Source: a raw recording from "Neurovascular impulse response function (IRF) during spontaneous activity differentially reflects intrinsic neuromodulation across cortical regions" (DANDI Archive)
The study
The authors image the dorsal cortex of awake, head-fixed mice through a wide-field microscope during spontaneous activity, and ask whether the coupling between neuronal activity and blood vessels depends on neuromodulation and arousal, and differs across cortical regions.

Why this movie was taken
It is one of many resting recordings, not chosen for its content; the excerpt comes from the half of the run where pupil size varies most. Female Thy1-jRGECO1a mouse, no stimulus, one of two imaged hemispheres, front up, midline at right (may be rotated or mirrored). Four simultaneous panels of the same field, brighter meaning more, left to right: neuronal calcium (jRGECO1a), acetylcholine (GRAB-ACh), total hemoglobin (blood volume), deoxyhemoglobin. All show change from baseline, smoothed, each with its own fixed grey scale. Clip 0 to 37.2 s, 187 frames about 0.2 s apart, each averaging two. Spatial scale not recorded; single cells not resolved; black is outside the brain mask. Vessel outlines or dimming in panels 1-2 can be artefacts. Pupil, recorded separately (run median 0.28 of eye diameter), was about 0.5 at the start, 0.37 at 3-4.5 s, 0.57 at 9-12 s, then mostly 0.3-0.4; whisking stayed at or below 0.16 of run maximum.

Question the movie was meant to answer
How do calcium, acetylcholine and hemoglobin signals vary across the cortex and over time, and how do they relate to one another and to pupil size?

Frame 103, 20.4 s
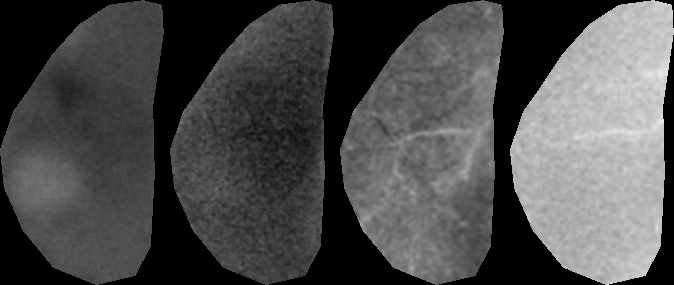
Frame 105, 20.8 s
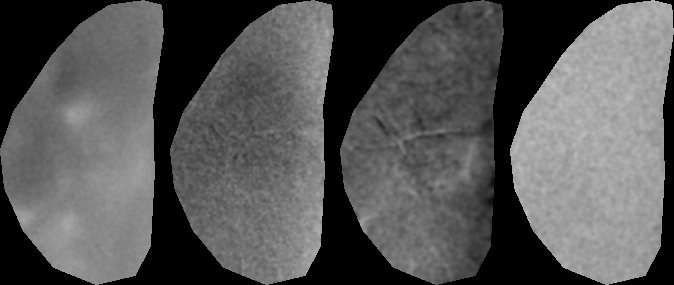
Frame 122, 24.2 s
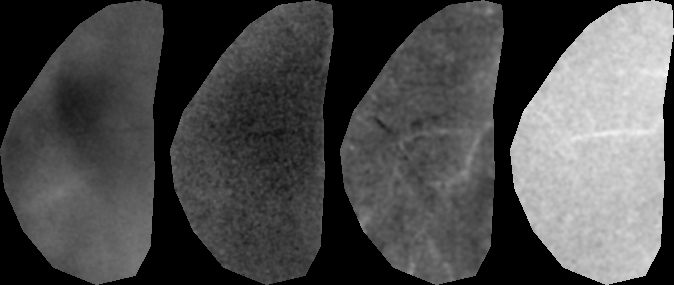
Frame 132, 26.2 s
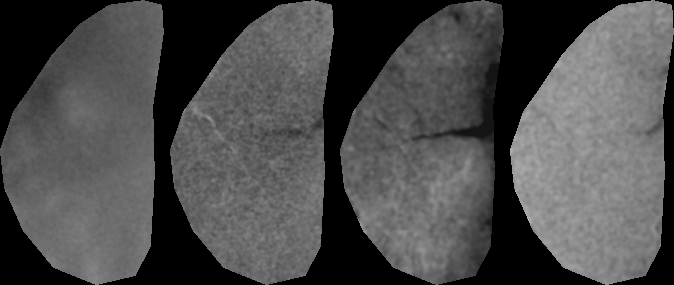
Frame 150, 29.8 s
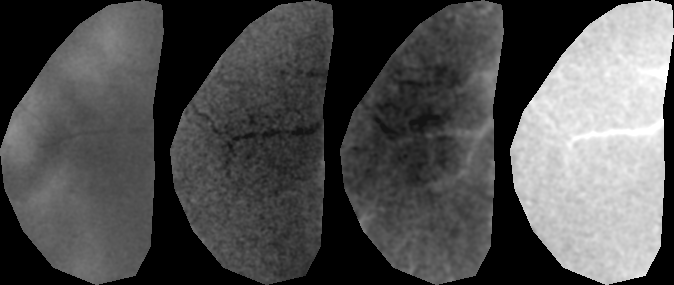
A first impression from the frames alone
The 'lateral tributary' may be an artery crossing the vein, so its early low deoxyhemoglobin could be arterial dilation and not downstream washout. Seen: the main vein swings both ways in deoxyhemoglobin, low at 2.0, 9.4, 32.8 and 37.2 s and strongly high at 20.0, 25.4, 29.8 and 34.0 s. The oblique vessel becomes clearly low (18.0, 21.2, 28.6, 31.8 s) but only faintly or not at all high, even when the main vein is at the display ceiling at 29.8-30.8 s. At 18.0 and 28.6 s its line appears to continue past the vein's lateral end instead of stopping at a junction. Established: arteries carry little deoxyhemoglobin, so a dilating artery can displace tissue signal and look low, and surface arteries often cross over veins. Inference: this vessel could be a middle cerebral artery branch. My lateral-first washout would then be a repeated arterial dilation preceding venous clearing, giving a readout of inflow and outflow in one field.

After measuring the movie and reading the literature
Supposed side vein is probably a crossing artery
In both recordings of one mouse, a vessel thought to drain into a large vein on the brain surface is most likely an artery passing across it: its oxygen-related signal continues beyond the vein into artery-like branches and tends to shift about a third of a second before the vein, although what causes the shift is untested.

What could not be tested comes first: no flow direction, baseline reflectance or respiration is available, so vessel identity and cause are inferred.

The first reader proposed that an oblique vessel, taken for a tributary of the main vein, is an artery crossing it, and that its low deoxyhemoglobin (HbR) reflects dilation. The crossing is well supported; the mechanism is not settled.

The vessel is dark in HbR in 4 of 4 quoted frames. It is not one-sided: the swing is symmetric about an offset, turns clearly positive in frames 150-154 (0.40 uM against 0.01 +/- 0.07 on shifted paths), and is centred on zero in the same mouse's other movie.

Beyond the vein the line carries the vessel's signal in 2 of 2 movies of this mouse. The excess over parallel lines is 0.34 and 0.37, never reached by 157 time shifts. An independent artery-like branch gives 0.32 and 0.30; seeds on the main vein and a venous tributary give nothing positive of note (-0.16 to +0.03).

The trunk leads the vein in all four testable movies by point estimate, but the bootstrap interval excludes zero in 3 of 4 (93: 0.19-0.43 s; 73: 0.34-0.56; 76: 0.26-0.44), covering two mice. Movie 95 fails (-0.34 to 0.50). Counting vein extremes, the trunk came first in 14 of 18, 15 of 19, 13 of 15 and 15 of 19 (93, 95, 73, 76), 57 of 71 in all. The a check comparison in mouse 153 uses a distal vein segment as the control.

Against my reading: the trunk's HbT/HbR ratio is nearer vein than artery branch; it correlates +0.25 with the venous tributary after tissue removal; leads shrink to 0.06-0.21 s without flank subtraction, and to 0.06-0.07 s in movie 95's low band. A companion vein could explain some of this.

On cause, HbO and HbR exchange nearly one for one in the trunk (-1.18 to -1.44), which suggests changing arterial oxygenation. But local HbT explains 25-61% of the trunk's HbR variance, so dilation has a share.

Could processing have made it? Averaging two 10 Hz frames treats all pixels alike and cannot make one vessel lead; it does limit precision. The 37 s excerpt did create the apparent one-sidedness, by sitting off the run baseline, and the display ceiling cut the vein's highs. Fixed-pathlength two-wavelength conversion could shape the HbO/HbR slope.

Nearest known work is PMC6893036: pial-artery oxygen follows respiration in awake mice. New here is only a resting artery-to-vein HbR lead in wide-field movies of two mice, and the correction that 'lateral-first washout' is probably on the inflow side.

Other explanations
1. Dilating artery displaces tissue signal (the first reader's mechanism): about 30% as main cause. For: local HbT explains 25-61% of trunk HbR variance. Against: near one-for-one HbO/HbR exchange; the vessel goes high as well as low; art1/art2 have larger HbT swings (0.39-0.48 against 0.33-0.36 uM) but under half the HbR swing.
2. Two-wavelength error with fixed tissue pathlengths (method in PMC11177117): about 20% as main source of the exchange-like slope. Untested. It would not by itself make the trunk lead.
3. Artery plus unresolved companion vein: about 25%, can coexist with A. For: vein-like ratio, lowest at the lateral edge; broader HbT peak offset by about 0.5 px; +0.25 correlation with the venous tributary. Against: one HbR peak and uniform lag along the vessel (0.00 to -0.04 s).
4. True venous tributary with earlier washout: about 12%. For: vein-like ratio, insecure lead in 95. Against: crossing line, artery-like partners, and a tributary at the same junction that leads far less in 93.
5. Lateral tissue changes earlier: weakened. Trunk leads its own flanks by 0.11 s (93) and 0.12-0.22 s (76, 73); other tributaries do not. But without flank subtraction leads shrink to 0.06-0.21 s.
6. Motion: unlikely; HbR and ACh have single coincident peaks.

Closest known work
Nearest: PMC6893036 (opened in passages): awake head-fixed mice; pial-artery oxygen follows respiration, arterial blood is not saturated at rest, locomotion raises oxygenation in arterial, venous and tissue compartments. Same: arterial oxygenation swings in awake mouse cortex. Differs: two-photon phosphorescence and locomotion; the passages read give no resting artery-to-vein HbR lag. What is left as new is only that lag in a wide-field resting movie, plus the correction for this vessel.
PMC12715225 (opened in part): anaesthetised rat; HbT vasomotion spreads along the middle cerebral artery, HbR in one animal aligned with draining veins. Same: arterial-led fluctuation. Differs: HbT, anaesthesia.
PMC11931294 (opened in passages): awake mice; artery and vein chosen by morphology and components of HbO or HbR change; draining-vein HbT falls early at locomotion. Same: separating vessel types by hemoglobin dynamics. Differs: locomotion, HbT.
PMC11177117 (opened in passages): imaging system; method only.

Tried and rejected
One-sided HbR as an artery marker: rejected; the clip's offset explains it. Lag gradient inside the main vein to get flow direction: only +0.04 s laterally to -0.07 s medially, too small for 0.2 s frames. First residual map also regressed out the main vein, which forces it to vanish; redone with tissue only and tested against a null. art1 HbT seed after removing tissue HbR and HbT: no clean tree. Pixelwise lag by ratio class: broad and overlapping. artA in mouse 153: too little HbR signal to time (r 0.13-0.57). Low band (0.05-0.5 Hz) lead in movie 95 falls to 0.06-0.07 s. Movie 16124007 not opened. Diameter not measured: vessel about as wide as the smoothing.

